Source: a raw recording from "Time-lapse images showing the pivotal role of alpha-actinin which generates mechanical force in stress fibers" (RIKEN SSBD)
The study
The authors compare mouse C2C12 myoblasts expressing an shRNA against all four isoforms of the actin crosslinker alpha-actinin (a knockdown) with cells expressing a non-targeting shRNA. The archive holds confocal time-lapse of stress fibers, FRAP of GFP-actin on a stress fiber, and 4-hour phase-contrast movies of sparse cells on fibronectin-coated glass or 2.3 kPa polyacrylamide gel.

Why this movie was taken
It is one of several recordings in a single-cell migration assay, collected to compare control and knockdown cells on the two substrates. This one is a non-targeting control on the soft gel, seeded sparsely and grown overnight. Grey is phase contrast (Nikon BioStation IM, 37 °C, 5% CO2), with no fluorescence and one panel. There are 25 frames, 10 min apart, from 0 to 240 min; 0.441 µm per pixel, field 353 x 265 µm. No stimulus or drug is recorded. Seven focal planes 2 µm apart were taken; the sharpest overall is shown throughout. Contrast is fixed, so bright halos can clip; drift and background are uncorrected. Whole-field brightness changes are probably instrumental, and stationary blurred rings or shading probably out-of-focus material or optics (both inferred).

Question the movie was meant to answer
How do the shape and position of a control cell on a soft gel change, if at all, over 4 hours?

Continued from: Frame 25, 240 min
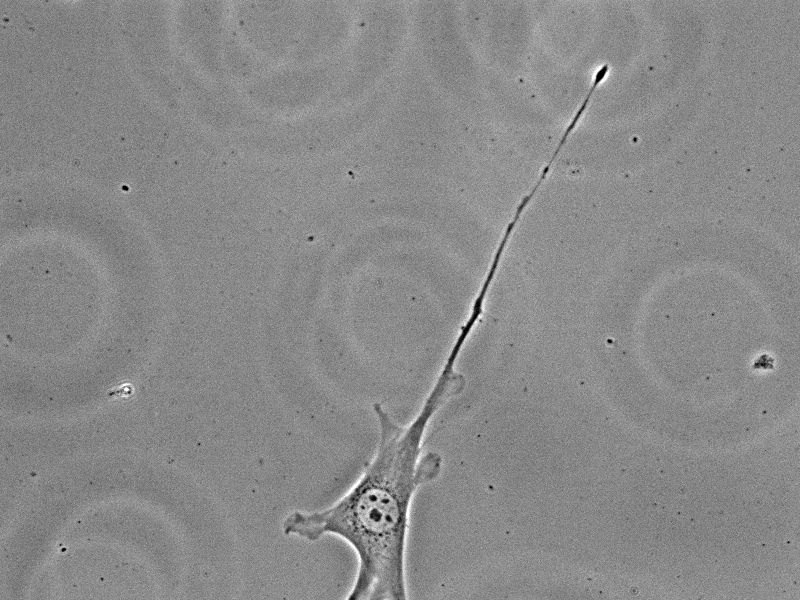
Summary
In a migrating myoblast, Arp2/3-driven actin assembly extends lamellae, integrin adhesions on fibronectin hold them, and myosin II pulling on alpha-actinin-crosslinked bundles draws in the body and rear. Those molecular roles come from other work; phase contrast shows only their outcome. This control cell stayed elongated, with a process at each end. From 0 to 40 min it reached outward at both tips while flank lamellae came and went, and its nucleus moved only about 8 µm. Most travel came between 50 and 160 min, in uneven steps toward the shorter process. The longer process's tip advanced about 25 µm the opposite way by 80 min, lay at or beyond the edge of the field from 90 to 120 min, then was back by 130 min and withdrew intermittently. From about 100 min the nucleus also rotated steadily in one sense, fastest at 110–130 min. From 140 min, sideways lamellae formed, collapsed and reformed, but the body turned only briefly, at 210–220 min, and had stopped advancing by 240 min. Probably, weakly held protrusions kept losing to contraction while a stubborn rear adhesion restrained the body.

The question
The cell changed both shape and position. Its nucleus ended about 60 µm from its start, averaging about 15 µm/h, mostly before 160 min (compare 0, 80, 160 and 240 min). Fixed marks on the gel show that this is not drift. The cell remained elongated, but the distance from nucleus to long tip grew from about 165 µm to 235–240 µm by 110–130 min, held there to a peak near 243 µm at 210 min, then fell to 220 µm. It grew because the body moved while the tip ended near its starting place. Flank lamellae turned over within 10–30 min. The answer is clear for body position but partial for shape, because the shorter process left the field from 40 min onward. One cell cannot show the effects of alpha-actinin or stiffness.

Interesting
1. The trailing tip was motile, advancing outward until at least 80 min before withdrawing. The cell may keep two competing fronts, and losing one may set its direction. I am confident of the motion but not of the cause. Rac and RhoA biosensors, or cutting the process with a laser, would test it.

2. Sideways lamellae returned to much the same place at 190, 220 and 240 min as the one that collapsed after 160 min, which left a dense fragment there at 180 min. Residual adhesions or shed membrane may give new protrusions a footing, but the fragment was no longer separate by 190 min and the spot was bare by 240 min, so visible residue cannot explain every return. Guidance is a guess, and a patch of denser fibronectin could do the same. Paxillin and membrane labels with fluorescent fibronectin would separate these.

3. The nucleus turned about 280° in its own plane between 100 and 240 min, always in the same sense, with about 110° of it at 110–130 min; before that it only rocked. The nucleoli kept their arrangement, so I am confident that the nucleus rotated as a unit. It began just after the nucleus had narrowed at 80–90 min and was re-rounding, so release from a tight fit may have freed it, though that squeeze was mild and the link is a guess. Dynein is reported to rotate nuclei in motile fibroblasts (a study cited in PMC3972233), and off-centre actin flow is another candidate. Imaging nucleus, centrosome and actin together, with dynein or myosin II inhibited, would test it.

